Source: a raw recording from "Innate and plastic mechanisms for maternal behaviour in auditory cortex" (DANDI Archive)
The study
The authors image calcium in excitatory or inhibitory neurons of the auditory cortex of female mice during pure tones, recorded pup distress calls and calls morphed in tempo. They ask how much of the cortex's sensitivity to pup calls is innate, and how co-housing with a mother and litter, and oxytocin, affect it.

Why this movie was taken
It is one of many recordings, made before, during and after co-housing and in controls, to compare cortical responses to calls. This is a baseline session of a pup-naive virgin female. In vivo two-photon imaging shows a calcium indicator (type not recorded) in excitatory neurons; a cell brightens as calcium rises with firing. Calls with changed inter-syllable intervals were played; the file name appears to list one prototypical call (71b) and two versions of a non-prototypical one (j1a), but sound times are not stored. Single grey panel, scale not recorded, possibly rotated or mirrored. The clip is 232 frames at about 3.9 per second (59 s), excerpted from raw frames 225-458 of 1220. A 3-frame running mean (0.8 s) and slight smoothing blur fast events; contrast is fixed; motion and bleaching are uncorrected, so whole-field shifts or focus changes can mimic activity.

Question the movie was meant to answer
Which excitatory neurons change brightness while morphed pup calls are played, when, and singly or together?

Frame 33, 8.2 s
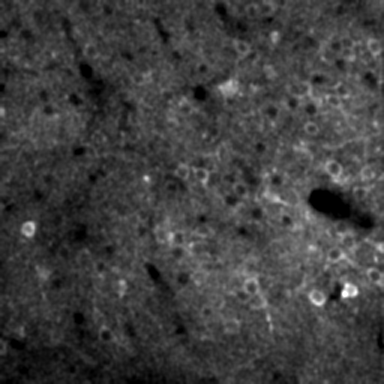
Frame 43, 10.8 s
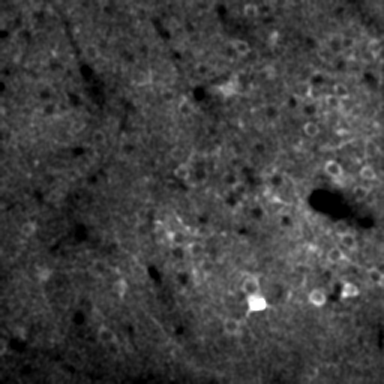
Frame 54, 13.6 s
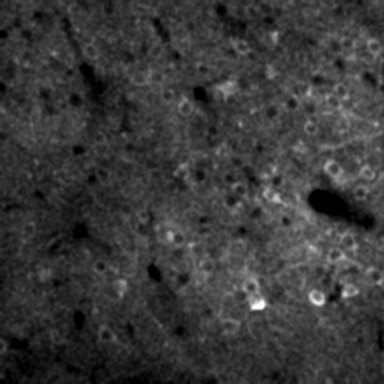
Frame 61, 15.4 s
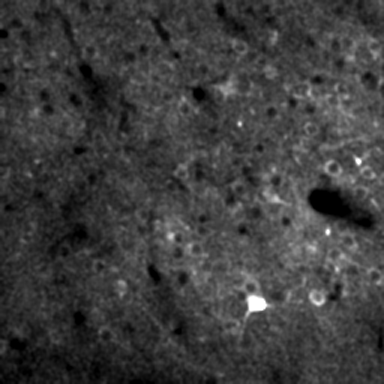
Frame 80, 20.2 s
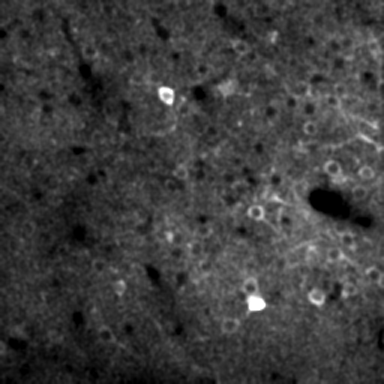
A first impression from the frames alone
A distant punctum appears to light up in step with the bursting neuron. Seen: a small spot at one fixed place is visible near 3.3, 10-11.8, 15.1-15.4 and 24.1-25.3 s, and faintly near 28.7 s. These times overlap brightenings of the paired neuron near 2.8, 10.2-12.5, 14.8-15.4, 23.6-25 and 27.4-29.2 s. The spot is weak or absent at 8.2, 13.3 and 18.4 s. It is also not obvious at 20.2 s, when the soma is full, so the match is incomplete. The notes recorded only its 11.3-11.8 s flash. Inference: it could be a bouton or distant branch of the paired neuron, or part of another cell sharing its input. If it is a bouton, one field would show both a neuron's bursts and its local output.

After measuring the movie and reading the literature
Distant spot flashed with neuron, then did not
A tiny bright spot far from a bursting brain cell flashed with most of its bursts in one recording but stayed silent during the one burst episode seen in a second recording of the same place, which makes it more likely, though not certain, that it belongs to another cell.

The tests that would settle parentage, tracing the process in a structural stack and using all raw frames with sound times, could not be run. The one test available came out against the idea that the spot belongs to the bursting neuron, but on one burst episode.

In a pup-naive mouse, one excitatory neuron bursts repeatedly during the first 30 s. A small spot ~180 px away rose in 7 of 10 windows in which the neuron was raised, about five independent bursts. All 30 frames with a clear spot signal had a raised soma. The correlation is 0.67, against at most 0.20 for shifted traces, and holds with unclipped neurites (0.62-0.74). The spot ranks first of 86 distant sites, and the average of other sites does not explain it. But it missed 3 of 10 windows, including the claimed flash near 3 s, where the resting spot was mistaken for a flash.

Another recording of this mouse, rec_15980849, images the same field. The spot is present and in focus. The neuron bursts once, with two peaks, and the spot follows 0 of 2. At the first peak the neuron's neurites average +452, above 8 of 10 main windows, and predict a spot rise of 1140 +/- 411; 63 was measured (z -2.6). Yet the size of that burst is uncertain: it clips fewer soma pixels (116 versus 157-160), and predicting from the left-hand patches makes the silence unremarkable (z -1.3). The second peak is inconclusive. Other sites that flash with the spot in the main movie are also silent.

I therefore favour a different parent cell (about 70%) over the same neuron (about 20%). The coincidence is seen; its cause is untested. Shared drive and chance cannot be separated. About 1-3% of distant site pairs in five movies correlate this strongly, so one strong partner among 86 is unremarkable.

Processing: no projection is involved. The 3-frame mean broadens events and hides sub-second order, but shifted controls carry the same smoothing. Fixed contrast clips the soma, so burst sizes are lower bounds. The excerpt matters most: 59 s chosen from longer files could by itself give a high correlation from few bursts, and one silent episode in the other. Halo or motion is unlikely.

The record does not mention puncta; the paper could not be opened. The nearest opened work groups neurites by correlation and checks groups in a second environment (PMC12121936). What is left as new is one soma-spot pair in one mouse. Axonal calcium follows spikes reliably but varies widely between boutons (PMC6664352), so a bouton that sometimes fails is not excluded.

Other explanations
1. Same neuron's bouton or branch, about 20%. For: best match of 86 sites, lag within a frame, 30 of 30 spot frames with a raised soma. Against: 0 of 2 peaks in 849 and 3 of 10 windows in main without a response. It could survive if the 849 burst was smaller than it looks, if the spot needs a high threshold, or if release-site calcium varies; clipping prevents measuring true burst size.
2. Slight focus difference hiding the neurite in 849, included in that 20% if same-cell. Against: resting spot present with 85% of its contrast, and 95% during the burst. Not excluded: the resting spot and the active neurite could be two objects at nearly the same place.
3. Light spread or halo from the clipped soma, <1%: compact spot ~180 px away and silent in 849 despite clipping.
4. Motion or focus artefact, 1-2%: shifts in frames 1-130 are small, and the spot rises >1300 units with or without background subtraction.
5. General population synchrony, below 10% as a sole cause: population timing exceeds independent shifts (sd 0.212 versus 0.147), but the mean of the other sites has r 0.03 with the spot and -0.13 with the soma. No 2-7 s stimulus rhythm was found, with no positive control. Specific shared input to two cells is not tested and sits inside the main explanation.
6. Chance pairing after selection, inside the main explanation: 23 of 1354 distant pairs in main (1.7%), and 1.1-2.65% in four other movies, reach r >= 0.65 (some of these pairs share a cell).

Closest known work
Nearest opened: PMC12121936 (passages), a toolbox that groups disconnected neurite ROIs as one neuron by pairwise correlation and uses grouping across two environments as ground truth; it discusses coactive axons of different cells. Same: correlation as evidence of parentage, checked in a second condition. Differs: hippocampal axons, many ROIs. Left as new here: only one soma-spot pair in one mouse, so essentially nothing general.
PMC6664352 (opened by passages): axonal transients reliably follow action potentials, but vary more than 10-fold between boutons of one cell. Same: bears on bouton failure. Differs: no soma and bouton in one field.
PMC6974354 (abstract only): high soma-trunk-tuft coupling in traced layer 5 V1 neurons. PMC12488484 (abstract only): diverse activity of boutons on one branch; keeps rival 1 alive.

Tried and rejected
Circular shifts and lags, population partial correlation and ranking of 86 sites: all supported the coincidence in main. Same-field test in rec_15980849: against. ROI size, position, background and focus checks: silence mostly robust (+97 over 188-196, null 95th percentile 150); with the largest positions searched a few larger ROIs reached 124-135 against null limits of 57-80, far below the 513-935 seen in main. Amplitude prediction: z -2.6 from soma neurites, only -1.3 from left patches. My earlier wording 'equally large burst' was withdrawn after a check. Who fires first cannot be resolved because of the 3-frame mean.

